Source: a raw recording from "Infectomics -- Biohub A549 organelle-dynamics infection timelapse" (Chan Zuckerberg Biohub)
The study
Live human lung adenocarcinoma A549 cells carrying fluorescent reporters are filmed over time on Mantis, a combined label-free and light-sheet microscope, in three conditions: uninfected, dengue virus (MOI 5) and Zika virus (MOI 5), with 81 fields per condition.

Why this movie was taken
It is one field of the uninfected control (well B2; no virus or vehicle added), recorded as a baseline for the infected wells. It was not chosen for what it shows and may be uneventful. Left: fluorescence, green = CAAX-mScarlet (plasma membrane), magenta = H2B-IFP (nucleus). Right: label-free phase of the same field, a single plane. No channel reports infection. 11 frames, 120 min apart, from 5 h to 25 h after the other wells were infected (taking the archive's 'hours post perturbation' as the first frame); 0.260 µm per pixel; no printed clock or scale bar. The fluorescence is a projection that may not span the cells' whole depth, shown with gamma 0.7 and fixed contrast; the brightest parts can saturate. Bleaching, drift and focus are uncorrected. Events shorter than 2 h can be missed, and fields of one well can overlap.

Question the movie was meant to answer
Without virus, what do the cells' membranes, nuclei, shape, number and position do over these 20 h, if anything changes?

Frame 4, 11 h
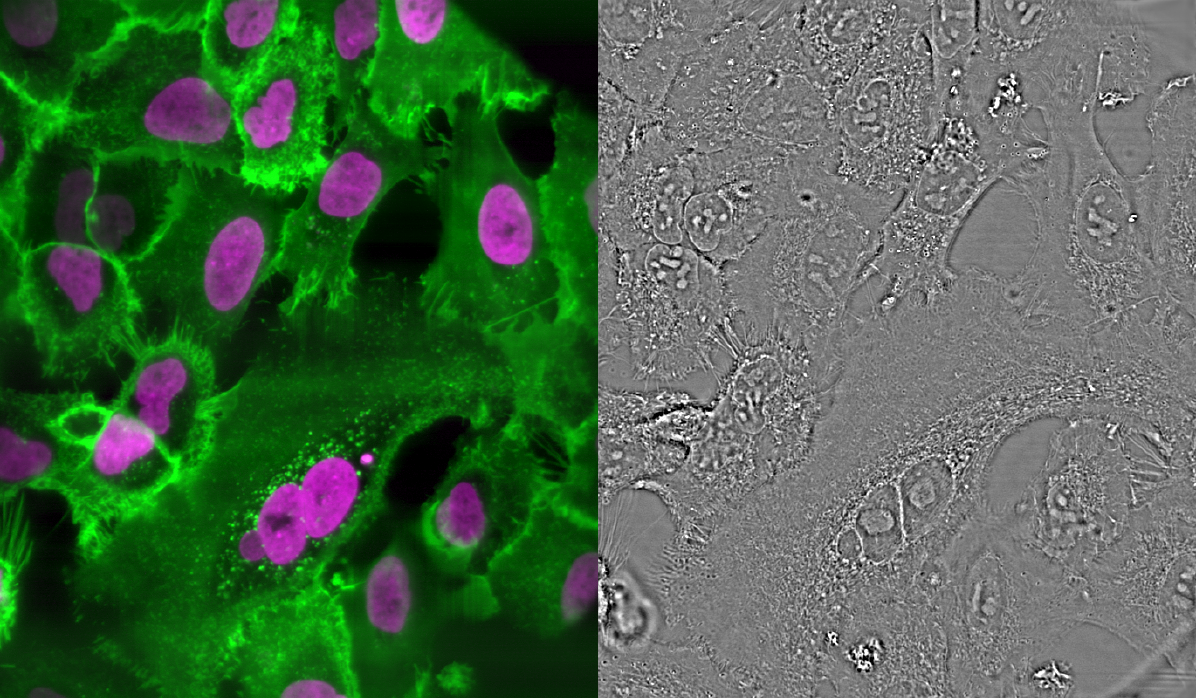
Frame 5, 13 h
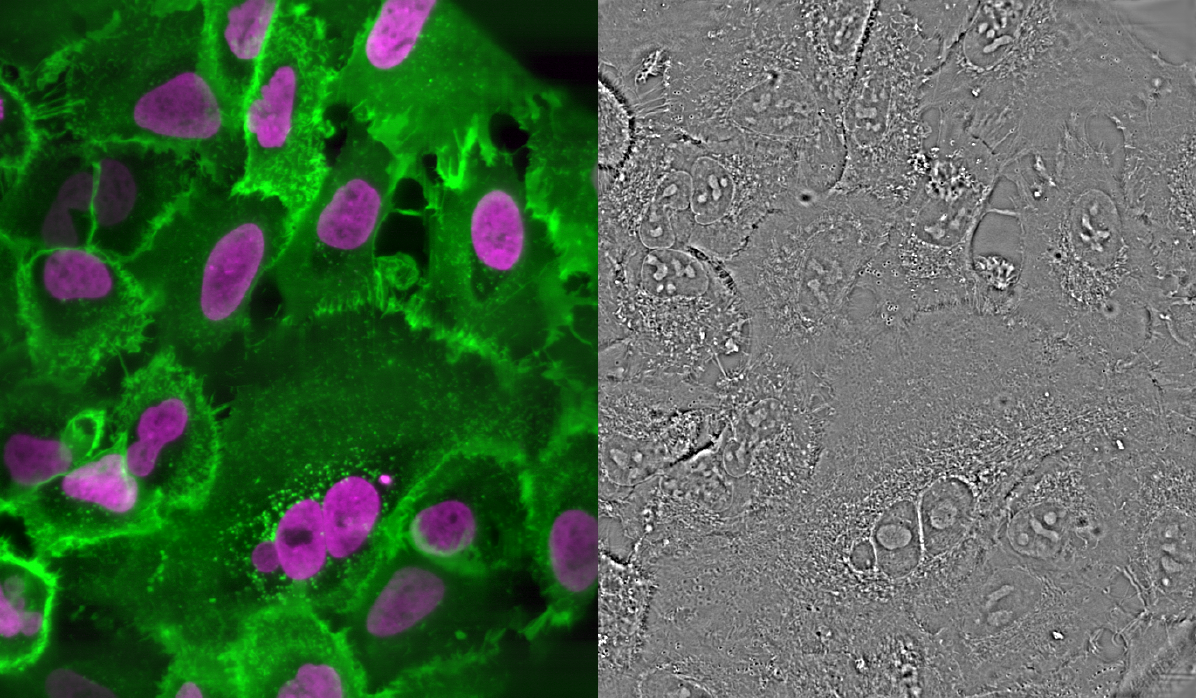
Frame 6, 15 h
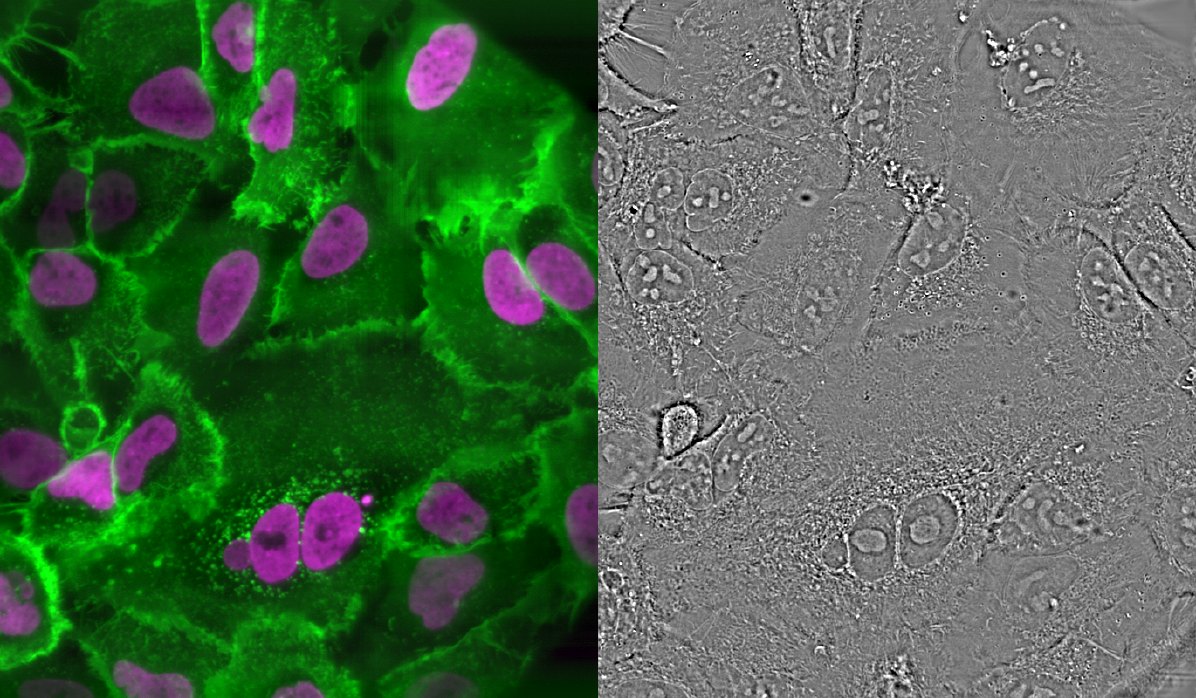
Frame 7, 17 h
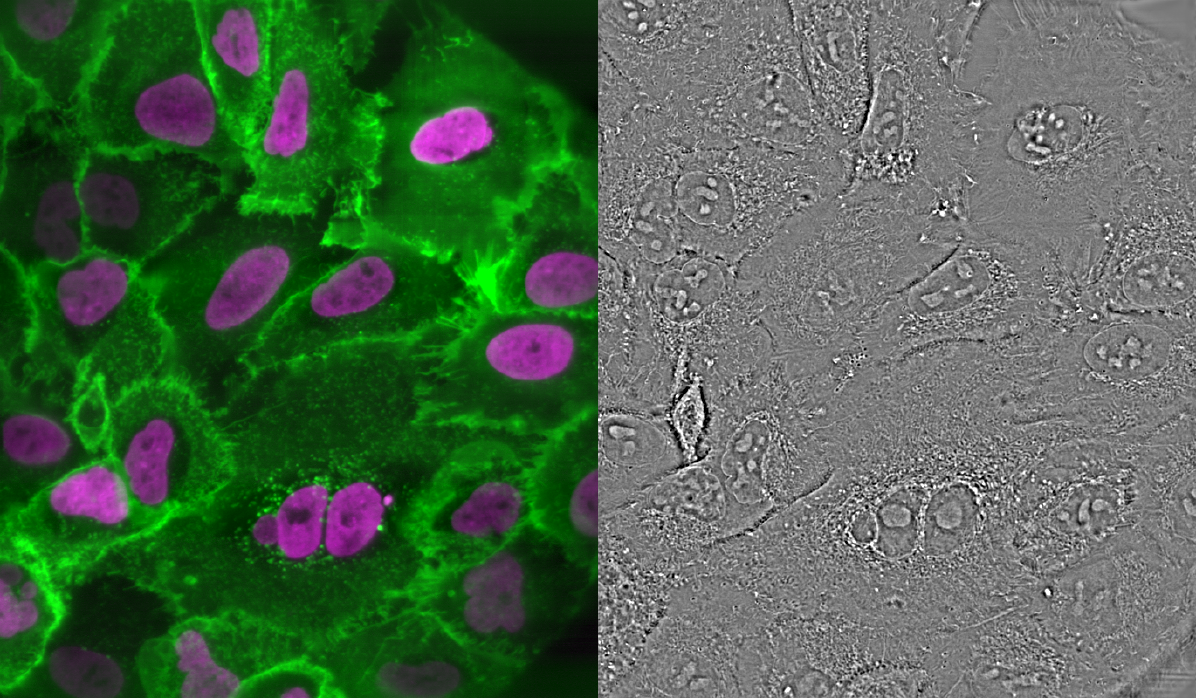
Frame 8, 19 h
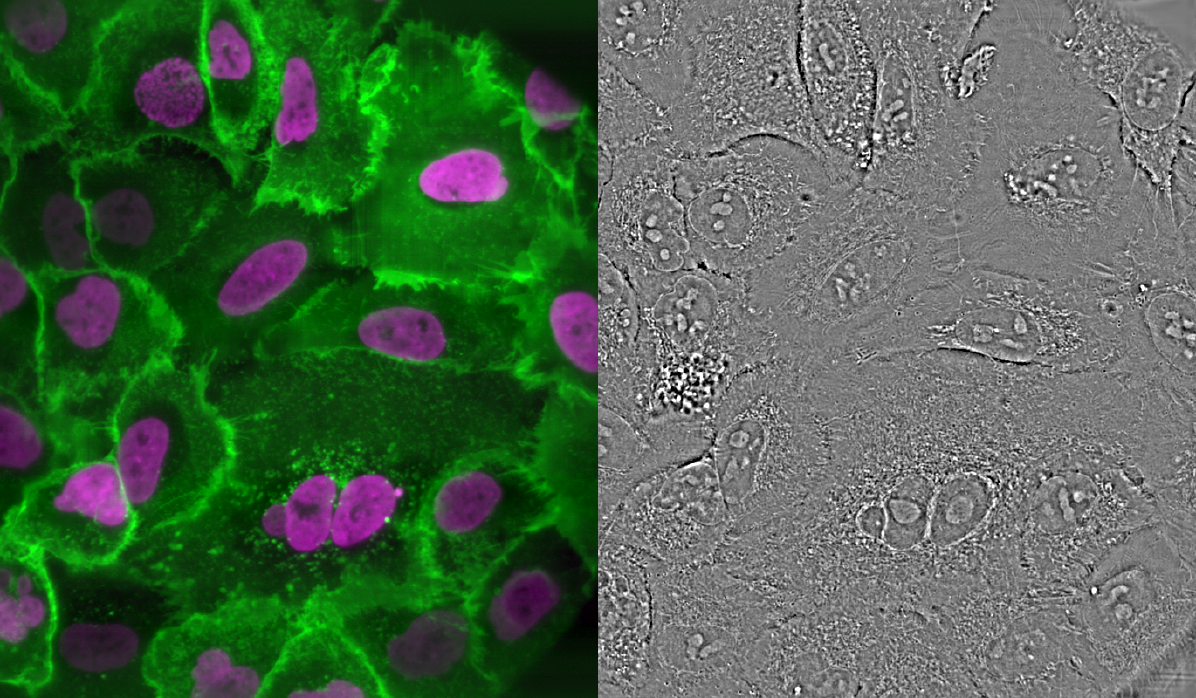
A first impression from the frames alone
Nuclei of three neighbouring cells turn in the same direction just after the gap seals. Seen: from about 13 to 19 h, by eye, the elongated nucleus swings clockwise from steep to oblique. The respread cell's nucleus turns from steep to nearly horizontal, and the giant cell's nuclear pair goes from tilted to horizontal. All three then largely hold their new orientation. The turn begins as the hole above the giant cell closes (13-15 h), and the bright-H2B cell moves in from the upper right over the same period. Established: nuclei are coupled to the cytoskeleton and tend to follow the cell's long axis. Inference: gap closure and the incoming cell may shear the patch and realign its stress axis, so the cells rotate as a coupled group. The notes treat these as separate nuclear shifts. Three nuclei in one field could still agree by chance.

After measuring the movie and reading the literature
Three neighbouring nuclei turn clockwise, perhaps by coincidence
In one uninfected culture three neighbouring nuclei turn clockwise within six hours, as nuclei here tend to do when their own cell changes direction, but the measurements do not show that neighbouring cells turn together.

Two tests bear against or are missing from the claim of coupled turning. Neighbouring nuclei do not turn together beyond shuffle, and closing gaps were not compared with places where none closes, so the cause is untested.

What was seen is real. Between 13 and 19 h, 3 of 3 named nuclei turn clockwise: the elongated one by 27°, the respread one by 66°, and the line joining the giant cell's two nuclei by 22°. The giant cell turns while the last opening closes and the other two mainly from 15 h, when no dark gap pixels remain. This is one event in one field.

In the same period two nuclei to the right turn the other way by the shortest path. One touches the frame edge, a half-turn ambiguity remains, and their new orientation is not shown to hold. The trio does not converge on one axis.

Turning with the cell itself is the best-supported part. In six movies, 114 of 177 nuclear turns of 15-60° agree in sign with the turn of the membrane texture around that nucleus, and 100 of 153 without this movie. A wider window gives a weaker result (102 of 177, p=0.13), and for the giant cell the texture is weak and returns to its starting angle.

Turning together is not shown. Neighbours within 200 px correlate at 0.06 (460 pairs in five uninfected movies, p=0.15). The test clearly detects a shared turn of 15° rms, marginally 10°, and could miss weaker coupling. In these frames 1 of 11 triplets turns in one sense, as random sense would give (p=0.60). Against coincidence, 6 of 82 triplets over the whole movie do so (p=0.07), and 12 of 196 in five uninfected movies (p=0.08 by shuffle, 0.047 with random sense). Only one of four other uninfected fields contributes, in the opposite sense, and none of 27 triplets in one Zika field. Windows and perhaps fields overlap.

A vertical squeeze fits six hand-picked units, but three other tracks in the same frames move away from horizontal, and neighbour-fitted strain does not predict turning.

I therefore put about 60% on own-cell turning with a coincidental shared sense, 15% on coupling and 10% on squeeze, with the rest undetermined. The archive has no paper. The nearest paper opened, PMC11059169, reports changing patches of cell orientation in MDCK layers. Only this trio beside a giant cell is left as new. Faster imaging around many gap closures would decide.

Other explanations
(a) The patch turns as a coupled group through gap closure and shear (first reader): about 15%. For: overlapping timing; the borderline triplet counts above; the elongated-to-respread line turns 25 to -22°. Against: the elongated-to-giant line turns only -71 to -73°; two adjacent nuclei turn oppositely; rotation of the neighbour constellation does not predict nuclear turning (r=-0.03, 0.10, 0.00 at 1, 2, 3 steps; p≥0.35). Gap closure was not tested as a cause: closing gaps were not scored against non-closing ones.
(b) Vertical squeeze turning nuclei toward horizontal by their shortest path: about 10%. For: respread-giant separation falls 314 to 191 px; six hand-picked units (elongated, respread, giant pair, bright, and two right-hand nuclei to frame 7) end nearer horizontal. Against: post hoc; several overshoot; elongated-giant spacing falls only 273 to 245 px; three other tracks in frames 5-8 move away from horizontal by more than 10°; over the main movie 20 windows move toward and 12 away, of 49. Neighbour-fitted strain does not predict turning (r=0.01, 0.02, -0.07; p≥0.27), but that fit had no positive control.
(c) Segmentation, drift or stage-rotation artefact: under 3%. Angles barely depend on cut-off and other nuclei turn oppositely in the same frames.
The remainder, about 12%, is undetermined.

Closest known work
PMC11059169 (opened, passages): confluent MDCK layers have patches of correlated cell-shape orientation (about 100 µm; stress about 50 µm; extensile patches decay in about 300 min); the authors judge patch changes to be mostly by rotation. Same: orientations change over hours across tens of µm. Differs: MDCK, many cells with stress measured, no turning of H2B nuclei, no gap or giant cell.
PMC6373915 (opened, passages): fibroblast nuclei align with newly formed substrate wrinkles, on a fitted timescale of about 2 h. Same: the nuclear long axis follows a mechanical cue. Differs: fibroblasts, imposed topography.
PMC11459176 (not opened, abstract): simulated shear-aligning flows give local nematic order. A mechanism like the first reader's, in simulation.
PMC12527913 (not opened, abstract): gap-edge curvature reorganises the ER, not nuclei.
Left as new: only this particular trio beside a giant cell, which is one event.

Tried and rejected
Neighbour-rotation correlation at one and three steps: no excess over shuffle. Positive control: a smooth rotation field implanted in the real turns was detected at 15° rms (C=0.31, 0 of 200 shuffles as high), marginally at 10° (p=0.035) and not clearly at 5° (p=0.06), one realisation each. The two-nearest-neighbour triplet test found 0 of 89 at three steps and misses the reported trio by design, because the giant's lobes count as neighbours and it lies about 270 px away; widened to 330 px it finds it. Neighbour-fitted strain and rotation: no prediction. Convergence on one axis: not seen, 65, 56 and 28° become 39, -10 and 5°. Not run: optical flow of CAAX (2 h displacements too large), gap-closing against non-closing regions, manual correction of every track; proximity tracking may mislink some nuclei. Frame 1 saturates in the nuclear channel and lies outside the claim.
Projection and excerpting: the projection could change the apparent outline of a nucleus that tilts in depth, but the giant's turn is measured from two centroids and the respread nucleus turns 66° at aspect ratio 1.5-1.9, so it is unlikely to make the turns. Two-hour sampling could hide larger turns or the wrong direction. The fields and frames were not averaged.

